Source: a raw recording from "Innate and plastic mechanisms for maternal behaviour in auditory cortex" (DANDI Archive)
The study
Mouse pups away from the nest emit ultrasonic distress calls, and virgin females can learn to retrieve them while co-housed with a mother and litter. The authors imaged excitatory or inhibitory neurons in the auditory cortex of female mice during tones, pup calls and tempo-morphed calls, to ask how much of the sensitivity to calls is innate and how experience and oxytocin shape it.

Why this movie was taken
It is one of many recordings made to compare call responses across cell types and experience, and was not chosen for what it shows. It shows left auditory cortex in vivo in a pup-experienced (co-housed) virgin female, C57BL/6. Two-photon imaging of an unnamed calcium indicator in inhibitory neurons; a cell brightens as calcium rises with firing. One grey panel. Pup calls with changed intervals between syllables were played, but sound times are not stored. The clip runs 0 to 58.62 s (230 frames, about 0.26 s apart), from raw frames 859-1092 of 1220. A running mean of 5 frames (1.3 s) and slight smoothing blur fast changes; fine flicker is photon noise. Contrast is fixed; motion and bleaching are uncorrected, so shifts of the tissue may also change brightness. Scale is not recorded; the picture may be rotated or mirrored.

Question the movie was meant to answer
Do inhibitory neurons in an experienced female's auditory cortex change their activity while morphed pup calls are played, and which cells do so?

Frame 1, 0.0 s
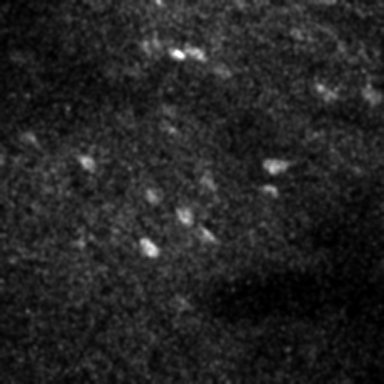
Inhibitory neurons of the left auditory cortex sit here at a mixed baseline: about fifteen to twenty scattered cell bodies stand out from a dim background, a few strongly and most faintly. The sparseness fits interneurons, a minority of cortical neurons; the excitatory cells between them carry no indicator and stay unseen, and the weak haze is probably labelled dendrites, axons and out-of-focus cells. The large dark zone is probably the shadow of an overlying blood vessel.

In auditory cortex generally, thalamic and local excitatory input drives interneurons, which release GABA onto pyramidal cells and each other, shaping when and how long the cortex responds to each syllable. Other work shows that oxytocin and maternal experience adjust this inhibition as virgins learn to retrieve pups. Changing the intervals between syllables tests how broadly these cells accept call tempo. Firing opens voltage-gated calcium channels, so a responding cell should brighten quickly and fade over about a second or more.

One frame cannot separate activity from expression. The brightest cell, one of a closely spaced pair, may be firing, but it may also hold more indicator or lie better in focus. Only a rise and fall relative to its neighbours would decide.

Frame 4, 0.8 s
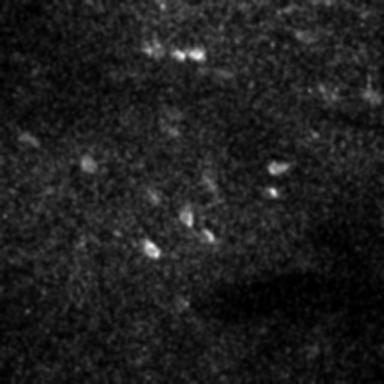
The tissue has probably moved relative to the imaging plane, so most changes here cannot yet be read as firing. Nearly all the cells drift together by a fraction of a cell body, and their outlines change too. The strongly lit cell in the lower centre gains a darker core, as expected when the plane cuts through a nucleus that holds little indicator, and a thin process, probably a dendrite, now shows above the cell at the far edge. Calcium entry would brighten a cell without reshaping it; breathing, pulse or body movement could do both.

Within the close pair, the brighter cell dims while its partner brightens over about half a second, and the small cell below the broad one becomes brighter and more compact. Real calcium rises in those two remain possible, but both change shape as they brighten. Several other cells dim together with the background haze, which loses about 15–20%. That could be the tail of an earlier shared activation draining from cells and neurites, but because the tissue moves at the same moment, neither recruitment of inhibition nor its release can be read here.

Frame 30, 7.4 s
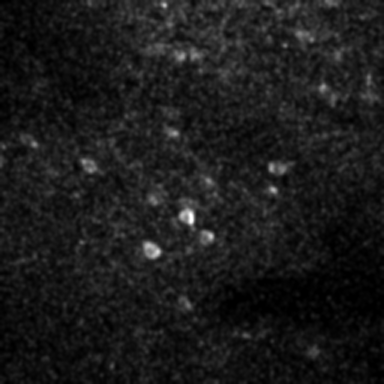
The inhibitory network still shows no clear call response, and the haze of labelled neurites stays nearly flat. Around 5 to 6.4 s the plane probably slipped to a slightly different depth. The brighter member of the close pair has already lost about half its signal by 2.5 s; its partner stays bright until about 5.5 s and then drops sharply within about a second, while the cell beside them fades more gradually. All three are dim by 7.4 s. A shared fall in firing could do this, but over the same interval a thin oblique neurite appears and fades near the middle of the field, and the small cell right of centre opens from a sliver into a rounded ring around a dark nucleus. Firing cannot change which part of a cell is sliced.

The central cell is the best candidate for real activity, but it comes second in a sequence. A body just above it appears from about 4.4 s and peaks near 5.1 s, as bright as the central cell; as that upper body fades, the central cell brightens steeply between about 6.1 and 7.2 s. Passing the plane from one body to the next would explain this order, though a burst in each remains possible. A decay without further reshaping would favour calcium. The strongly lit cell below it stays roughly steady, arguing against field-wide recruitment of inhibition.

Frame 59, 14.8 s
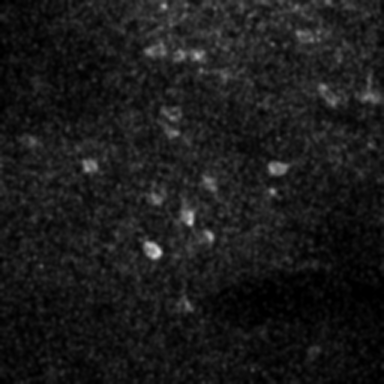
Inhibitory neurons still show no shared call response, and the central cell's test for real activity comes out unclear. It fades between 7.4 and 10.0 s, a plausible time for calcium to be cleared after a burst. But the faint body or process above merges with its outline as it fades, and it partly brightens again by 11.3 s, so shifting depth remains at least as likely.

Its lower neighbour shows the slippage plainly: its ring collapses to a thin sliver by 8.7 s and never fully reopens. By 14.8 s a faint ringed soma has emerged farther up, while the broad cell has lost its hollow centre.

The strongly lit cell is now a modest candidate, brightest around 12.3 s and dimmer by 14.8 s with less reshaping than its neighbours. The small cell below the broad one peaks at about the same time. Shared sound drive could explain this, but so could a brief return of the plane, since a faint soma beside the strong cell also reappears then.

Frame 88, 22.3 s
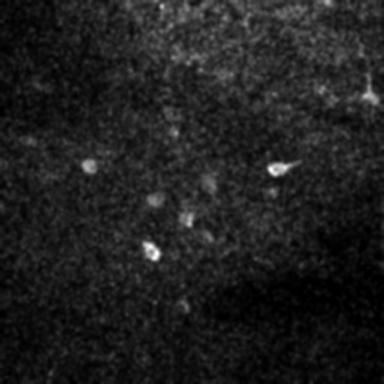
The broad inhibitory neuron right of centre becomes the most striking candidate for activity, most of all in the last half second. From about 22.0 s its soma climbs steeply, roughly 50% above its level at 21.5 s by 22.3 s, while the haze of labelled neurites across the upper field starts to rise with it. That joint start looks like calcium entering one soma and many neurites at once, the first hint of a shared drive here.

Its earlier changes are harder to credit. It also brightens moderately towards 19.5 s, but its dark nuclear core and a tapering process, probably a dendrite, come and go: the process shows at 17.4, 19.7 and 22.3 s and is much weaker at 18.4 and 21.0 s. Tissue rocking through the plane explains that alternation. Other cells support a depth shift: the row of three neighbouring somata fades into the haze by about 18 s and has not returned by 22.3 s, while the cell at the far edge sharpens, with its process, at 19.7 and 22.3 s.

The strongly lit cell rises from 16 s to a maximum near 20 s and then declines. That slow rise could be prolonged firing, but its core and outline change too by 22.3 s.

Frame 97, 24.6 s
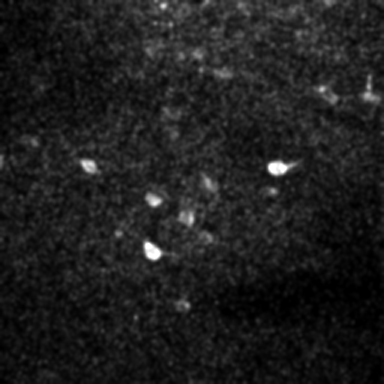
A subset of inhibitory neurons and the surrounding neurites probably activate together, the clearest shared recruitment so far. The haze, probably labelled dendrites, axons and out-of-focus cells, surges to about 60% above its level at 21 s in the upper field, peaks at 22.8–23.0 s and drains by about 24.5 s. The broad neuron rises with it, its soma brightening by half again before meeting the display limit and its dendrite peaking near 23.3 s. The rounded soma above the strongly lit cell doubles by about 24.2 s, and the isolated ringed soma to the left and the strongly lit cell gain roughly a third to a half. Neurites brightening before somata fits calcium dynamics: in striatal interneurons, labelled neuropil reports collective spiking and leads the somata (PMC6338468).

A depth shift is a weaker rival for this event. During the surge's first second the row of three, the small cell below the broad neuron and the central cell barely change, and the broad neuron keeps its outline. Some slicing does change later: the rounded soma becomes lopsided and the oblique cell beside the far edge re-forms a ring. Recruitment is therefore selective rather than universal. Its trigger, whether a call, arousal or a body movement, is not reported.

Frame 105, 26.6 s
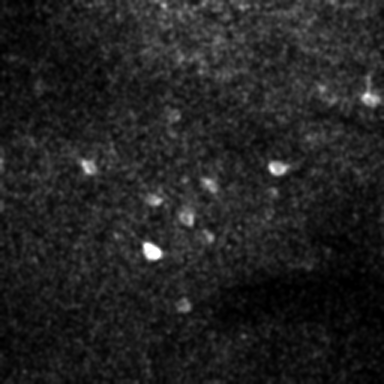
The shared activation subsides in its main followers. The broad inhibitory neuron's soma dims from about 24.8 s to a low near 26.1 s, the rounded soma above the strongly lit cell loses about a third, and the isolated ringed soma dims slightly, a pace that fits calcium being cleared after firing slows. The broad neuron's dark core reappears as it dims, which supports clipping as part of the reason the core had filled in. Its dendrite fades as well, as clearance from the neurite would produce, although a small change of depth could add to this.

A second phase is already starting. From about 25.3 s the haze of neurites rises again, this time in the lower field too, and by 26.6 s the broad neuron is turning upward. Other cells change in ways that do involve slicing: the far-edge neuron's soma fills out and peaks near 26.1 s while its process weakens, and the oblique ringed cell beside it breaks up. The strongly lit cell and the soma just above the central cell peak at the same moment, so firing and a change of plane are hard to separate there. The network is thus between two phases of activity rather than uniformly silent.

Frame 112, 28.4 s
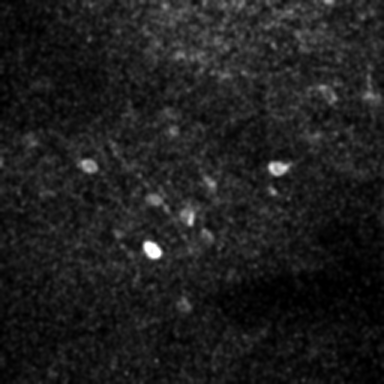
A second shared rise runs through the inhibitory network. The haze of labelled neurites peaks at about 27.4 s, roughly 40% above its low at 25.1 s, across upper and lower field. The broad neuron brightens by more than a quarter to the same time and then dims, keeping its outline; the isolated ringed soma to the left peaks near 27.6 s, and the rounded soma gains slightly. The return of the same cells makes common drive, with calcium entering somata and neurites together, the likelier reading for them.

Tissue movement acts on other cells at the same time. The far-edge neuron and the oblique ringed cell beside it trade places: the first loses its soma between about 27.1 and 27.9 s, leaving mainly its process, while the second re-forms a ring by 27.6 s. Independent firing would not rebuild a soma outline. A long, thin, beaded neurite also emerges by 27.6 s, running obliquely past the rounded soma toward the central cell, and weakens by 28.4 s; it could have lit up with the haze or slid into the plane. The central cell gains a bright sliver along one edge, so its local brightening may be a new slice. The strongly lit cell stays near its display limit, hiding any modest calcium change.

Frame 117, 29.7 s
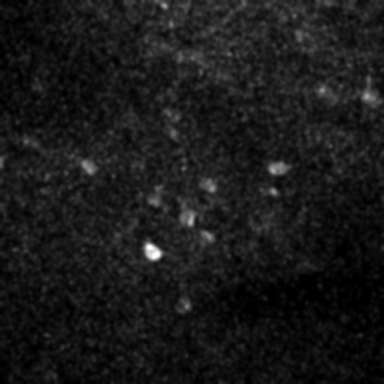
The shared activation drains away from the inhibitory cells that carried it. Between 28.4 and 29.7 s the broad neuron loses almost half its signal, the isolated ringed soma to the left and the rounded soma each lose more than a third, and the strongly lit cell falls enough to come partly out of clipping. The haze falls by about a quarter in the upper field over the same time. The central cell's lower neighbour, the soma just above the central cell and the faint row do not dim with them, so this selective fall fits calcium clearing from somata and neurites after common drive ends better than a general loss of focus.

A change of slice is superimposed. The far-edge neuron regains its soma from about 28.9 s while the oblique ringed cell beside it breaks down to a small spot, repeating their exchange near 25.6 s. The broad neuron's dark core blurs away as it dims, which clipping cannot do in a fading cell. The ringed soma narrows to an oblique patch, the long neurite disappears, the central cell loses its bright sliver, and the lower neighbour narrows to a streak. The plane has probably shifted while inhibition was already declining.

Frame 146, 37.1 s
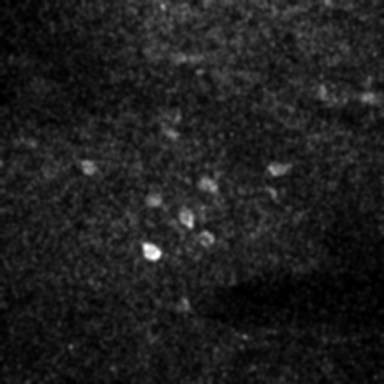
The broad inhibitory neuron goes through another possible spell of firing, this time without a shared event. Its soma brightens by 31.0 s, stays raised until about 35.3 s, then dims by 37.1 s, while the haze of labelled neurites stays nearly flat and the isolated ringed soma and rounded soma do not follow. The strongly lit cell brightens near 31 and 34 s, so it may share part of the drive, but it is close to its display limit. Repeated bursts could hold the broad neuron's calcium up for several seconds. However, its core and tapering dendrite change from moment to moment, and its final dimming comes with a clear depth shift.

That shift shows best in the central cell's lower neighbour, which narrows to a streak at 35.8 s and reopens as a ring around a dark nucleus at 37.1 s, its first clear ring since about 8.7 s. Meanwhile the small cell below the broad neuron thins to an arc, the far-edge neuron loses much of its process, and the soma above the central cell fills out. Part of the row of three also reappears near 33 s and fades again. Firing cannot reshape so many cells at once, so tissue movement is probably the main cause of these changes.

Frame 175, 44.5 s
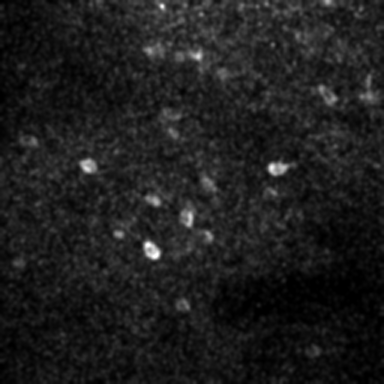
The inhibitory neurons mostly re-emerge because the plane has probably returned toward an earlier depth, not because a call has recruited them together. By 44.5 s several somata regain sharp outlines at once: the row of three, the oblique ringed cell and the small soma beside the strongly lit cell, plus a faint ring beyond the vessel shadow. Their earlier disappearance was therefore probably loss of focus, not lasting silence. The strongly lit cell also shows its dark core again. The haze of labelled neurites stays nearly flat throughout, so no shared surge accompanies this return.

The broad neuron and the isolated ringed soma to the left brighten together by 38.4 s, dim near 41.0 s, and recover by 42.0 s. Shared excitatory drive could pair such distant interneurons. But at the 41.0 s dip the rounded soma stretches and the central cell blurs, which favours movement. The lower neighbour loses its ring by 38.4 s and the soma above the central cell, bright near 38 and 40 s, fades afterwards, so recruitment remains unsupported here.

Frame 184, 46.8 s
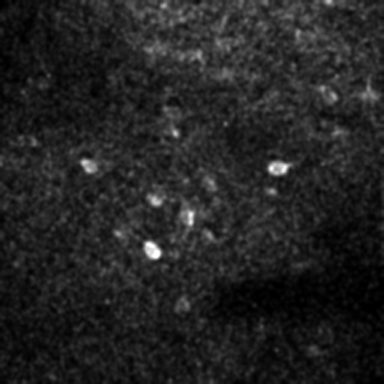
Several inhibitory neurons and the surrounding neurites brighten together late in this interval, probably another shared activation, although the tissue also shifts as it starts. The cells are fairly steady until about 45.6 s. By 46.1 s the broad neuron has changed from a tapered soma to a rounder ring around a dark nucleus with a shorter dendrite, and the isolated ringed soma to the left has narrowed to an oblique patch, as expected from a new slice.

From 46.1 to 46.8 s the haze then rises by about a third across upper and lower field, and the broad neuron and the isolated soma gain more than a third, with the rounded soma rising about as much as the haze. These are the same cells that rose with the haze near 23 and 27.4 s, and they gain with little further reshaping, which makes common drive the better explanation for them. The row of three and the oblique cell fade meanwhile, so the rise is selective, and some cells still follow the plane. The central cell's gain is again a bright sliver along one edge, and the strongly lit cell's core fills in near the display limit, so neither adds firm evidence.

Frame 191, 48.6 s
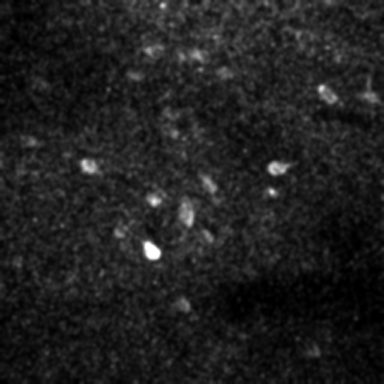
The shared activation peaks and starts to drain. The haze of labelled neurites and the broad inhibitory neuron both reach their maximum at about 47.4–47.6 s, the broad neuron with its core filling in and its dendrite lengthening, and both fall clearly by 48.6 s. The rounded soma above the strongly lit cell peaks later, near 48.4 s, and the isolated ringed soma holds its gain, as the slower rise and clearance of calcium in somata would allow. The early and late followers point to a common drive whose effect lasts about two seconds, though nothing reports whether a call set it off.

The tissue also rocks back toward an earlier view. By 48.1 s the row of three re-emerges, the oblique ringed cell sharpens, the soma above the central cell becomes a defined oblique body, and the central cell exchanges its bright sliver for an elongated ring. Those changes of outline are probably movement rather than firing.

The strongly lit cell's core stays filled although several neighbours resemble their 44.5 s views. Raised calcium could explain that, but its outline is now more pointed and it sits at the display limit.

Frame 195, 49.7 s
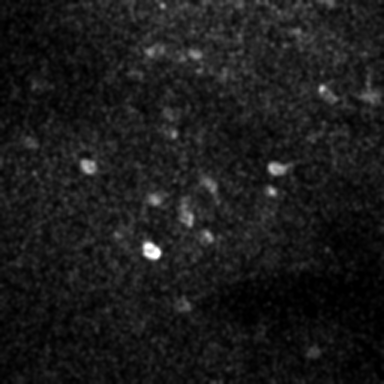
The cells that rose together now come down together, so the shared activation is probably ending. Between 48.6 and 49.7 s the rounded soma dims by about 30%, and the broad neuron and the isolated ringed soma by roughly 15%, as the haze of labelled neurites also falls by about 15%. Calcium clearing from somata and neurites after common drive would do this.

The strongly lit inhibitory neuron regains its dark core gradually from about 49.1 s. A fall in calcium would bring the soma below the display limit and uncover the indicator-poor nucleus, in step with the others. But its pointed outline also becomes blunter, as expected if the plane now cuts the cell elsewhere.

Movement continues in other cells. The small soma beside the strong cell fades almost completely, and the central cell loses its elongated ring and keeps mainly its lower end. The central cell's lower neighbour instead brightens and widens, the small cell below the broad neuron brightens to about 49.4 s, and the oblique ringed cell shrinks toward one bright end. These mixed changes lie outside the group that follows the haze, so they do not argue against a shared decline within it.

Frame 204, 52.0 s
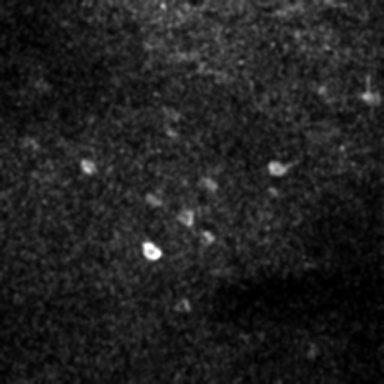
The inhibitory network first finishes its decline and then shows a smaller shared rise. The haze of labelled neurites reaches a low near 50.2–50.7 s and then climbs by about a third to 52.0 s, in upper and lower field alike. The broad neuron, the strongly lit cell and the rounded soma dim to about 50.4–50.9 s and recover with it by roughly a quarter to a half, and the isolated ringed soma gains a little. Weak common drive would lift somata and neurites together like this.

The row of three fades by about 51.2 s, but this begins while the haze is still at its lowest, so that loss belongs to a depth shift and not to neurites replacing somata in the plane. The small cell below the broad neuron fades alongside the row, pointing to the same cause. The far-edge neuron and the oblique ringed cell exchange once more: the ring shrinks to a faint spot as its neighbour's process sharpens and its soma brightens by 51.7 s. The same pairing near 25.6 and 28.9 s points to a recurring tissue position. The central cell loses its upper part and its lower neighbour curves into an arc, so these cells still report movement more than firing.

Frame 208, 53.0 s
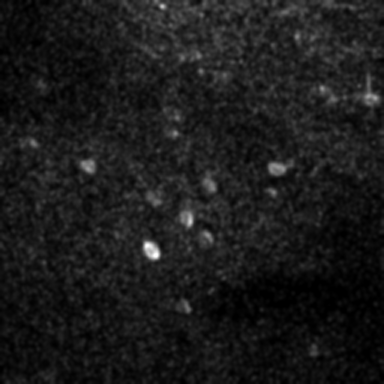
The smaller shared rise is probably ending. Over this second the broad neuron, the strongly lit cell, the isolated ringed soma and the rounded soma each dim by about a fifth, and the haze of labelled neurites falls by nearly a fifth with them. The row and the small cell below the broad neuron do not fall, so the loss is selective: it fits common excitatory drive easing and calcium being cleared from somata and neurites.

The plane also seems to shift. The strongly lit cell narrows from a wide ring to a slim oval with a less distinct core. Its loss of brightness is now partly readable because much of its soma drops below the display limit, yet a slice nearer the cell's margin would add to it. The broad neuron's dendrite shortens and fades from about 52.5 s as its soma flattens. The lower neighbour dims to a thin arc on a faint ring, while the central cell becomes a compact oval with a brighter edge. The far-edge soma spreads sideways and the oblique ringed cell partly re-forms by 52.7 s. Movement therefore probably reshapes cells during a real, modest release of inhibition.

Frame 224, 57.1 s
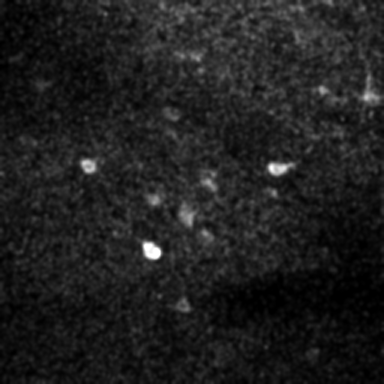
The inhibitory neurons that dimmed together by 53.0 s brighten again in two steps, so shared drive is plausible though modest. The broad neuron and the isolated ringed soma to the left both rise to about 54.8–55.0 s, dip near 56 s, and rise again to 57.1 s, and the strongly lit cell follows slightly later. The haze of labelled neurites changes only slightly around the first step and begins to climb in the last half second, so the second step may be the start of a wider activation.

Changing slices complicate each cell. The broad neuron's soma rounds as its dendrite thins around 55.8–56.3 s, and both are bright again at 57.1 s; two bursts could do this, yet the changing dendrite also fits tissue rocking through the plane. The strongly lit cell first reopens around a dark core at 53.8–54.3 s, then fills in from about 55 s. Rising calcium could hide the core at the display limit, but the cell also becomes pointed and then two-lobed.

Elsewhere the lower neighbour shrinks to a weak streak, the central cell blurs into a dim wedge by 57.1 s, and the oblique ringed cell, fuller near 54.3 s, reduces to a spot as the far-edge soma becomes compact. That familiar exchange is probably movement.

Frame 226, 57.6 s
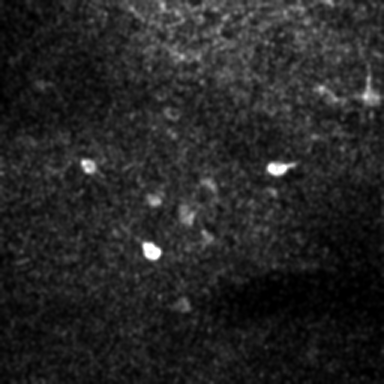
A new shared activation begins. The haze of labelled neurites rises by about a third in half a second, most strongly in the upper field but also across the middle, while the vessel shadow does not brighten. The broad inhibitory neuron gains about a third with it, its dendrite becoming brighter and more distinct while its outline changes little, as calcium entering soma and dendrite during a burst would do. The rounded soma and the far-edge soma each gain about a quarter, and the isolated ringed soma gains slightly. The brightening of neurites and several separate somata together points to common drive rather than one cell's private burst or a uniform rise in illumination.

The broad neuron's nearly filled core could follow from display clipping, which also hides any change in the strongly lit cell. Some movement continues: the soma above the central cell loses its upper patch and becomes an arc, and the oblique ringed cell extends from a spot into a slanting streak. The far-edge soma stays bright this time, so this is not simply their usual exchange. Nothing shows whether a call, arousal or a body movement started the event.

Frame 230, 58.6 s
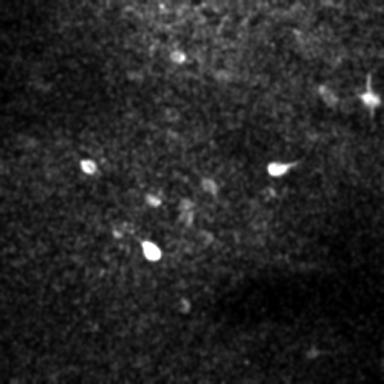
The activation spreads through much of the labelled inhibitory network as the clip ends. The haze of neurites peaks at about 58.1 s, roughly 80% above its level near 55.3 s, and then starts to fall. The broad neuron stays bright, its core filling by 57.9 s, although clipping hides any further gain. The isolated ringed soma and the rounded soma each gain about 30%, the far-edge soma more than half with an abrupt last step, and the small soma beside the strongly lit cell reappears. A compact soma with a darker centre emerges from the upper haze, already rising at 57.6 s and about twice as bright by 58.6 s. The somata climb on as the haze turns down, as slower calcium changes in cell bodies would produce.

Recruitment is selective: the central cell dims and its lower neighbour fades. Movement also contributes, since a second process sharpens opposite the far-edge neuron's first, the oblique neighbour broadens and dims at the end, and the strongly lit cell tapers as it loses its core. New slices alone would not lift so many cells with the neurites.

Without sound times, this event cannot be called a response to a call; arousal or a body movement could recruit the same cells.

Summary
Interneurons in auditory cortex are driven by thalamic and local excitation and release GABA, shaping when and how long the cortex responds to each syllable. Here two processes overlap. First, the tissue moves through the imaging plane: the row of three, the small cell below the broad neuron and the cell beyond the vessel shadow fade and return together, and the far-edge neuron and its oblique neighbour repeatedly exchange outlines. Second, a subset of cells activates with the haze, which is probably labelled dendrites and axons. The haze surges near 23, 27.4, 47.5, 52 and 58 s, by about 35–80% in the upper field and little in the vessel shadow. The broad neuron, the isolated ringed soma, the rounded soma and, as far as clipping allows, the strongly lit cell rise with it or up to about a second later and fade over one to a few seconds. The largest events are at 22–24.6 s and from 57.1 s to the end. The cells that reveal depth changes do not follow the haze, so most of this second pattern is probably calcium. The compact soma in the upper haze at 58.6 s lies where the brighter member of the early pair lay, so it is probably that cell.

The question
The movie answers in part: some inhibitory neurons very probably changed activity, but none can be tied to morphed calls. The broad neuron is the best candidate; its soma and dendrite rose with the neurites at 22–23 and 57.1–57.6 s with little reshaping. The isolated and rounded somata are good candidates because they joined repeated events. The strongly lit cell is limited by clipping and the far-edge cell by reshaping. Recruitment was shared but selective: the row, the central cell and its lower neighbour did not follow consistently. Sound times are missing. Another morphed-call recording and a tone recording from this mouse show similar haze surges, with the broad neuron again tending to follow, so such surges are not specific to morphed calls. This recording has no naive comparison and cannot show what experience changed. Nor does it rule out call responses.

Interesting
1. The shared events may track the animal's state rather than the calls. In mouse auditory cortex, brief whisking twitches are represented by a subset of neurons and can occur spontaneously or follow sounds (PMC13326863), and VIP interneurons are activated by movement (PMC6751373). A twitch could also explain why some events coincide with tissue shifts. Moderate confidence that the events are neural, low confidence in the cause. Test with face and running video, sound times and a calcium-independent second label.

2. The haze often peaks before the somata. In striatal cholinergic interneurons, labelled neuropil reports collective spiking and precedes somatic signals (PMC6338468); the same may hold for these neurites, which would make the haze a readout of local inhibition. Moderate confidence in the timing, low confidence in the mechanism, because the movie averages over 1.3 s and clipping hides some peaks. Test with faster imaging and a soma-targeted indicator.

3. The far-edge neuron shows two opposite processes at 58.6 s, while the broad neuron shows one tapering dendrite. The first could be a bipolar type; VIP cells are often bipolar (PMC5141346) and inhibit other interneurons. The shape is fairly clear; the identity is a guess. Test with a depth stack and post hoc VIP, somatostatin and parvalbumin staining.

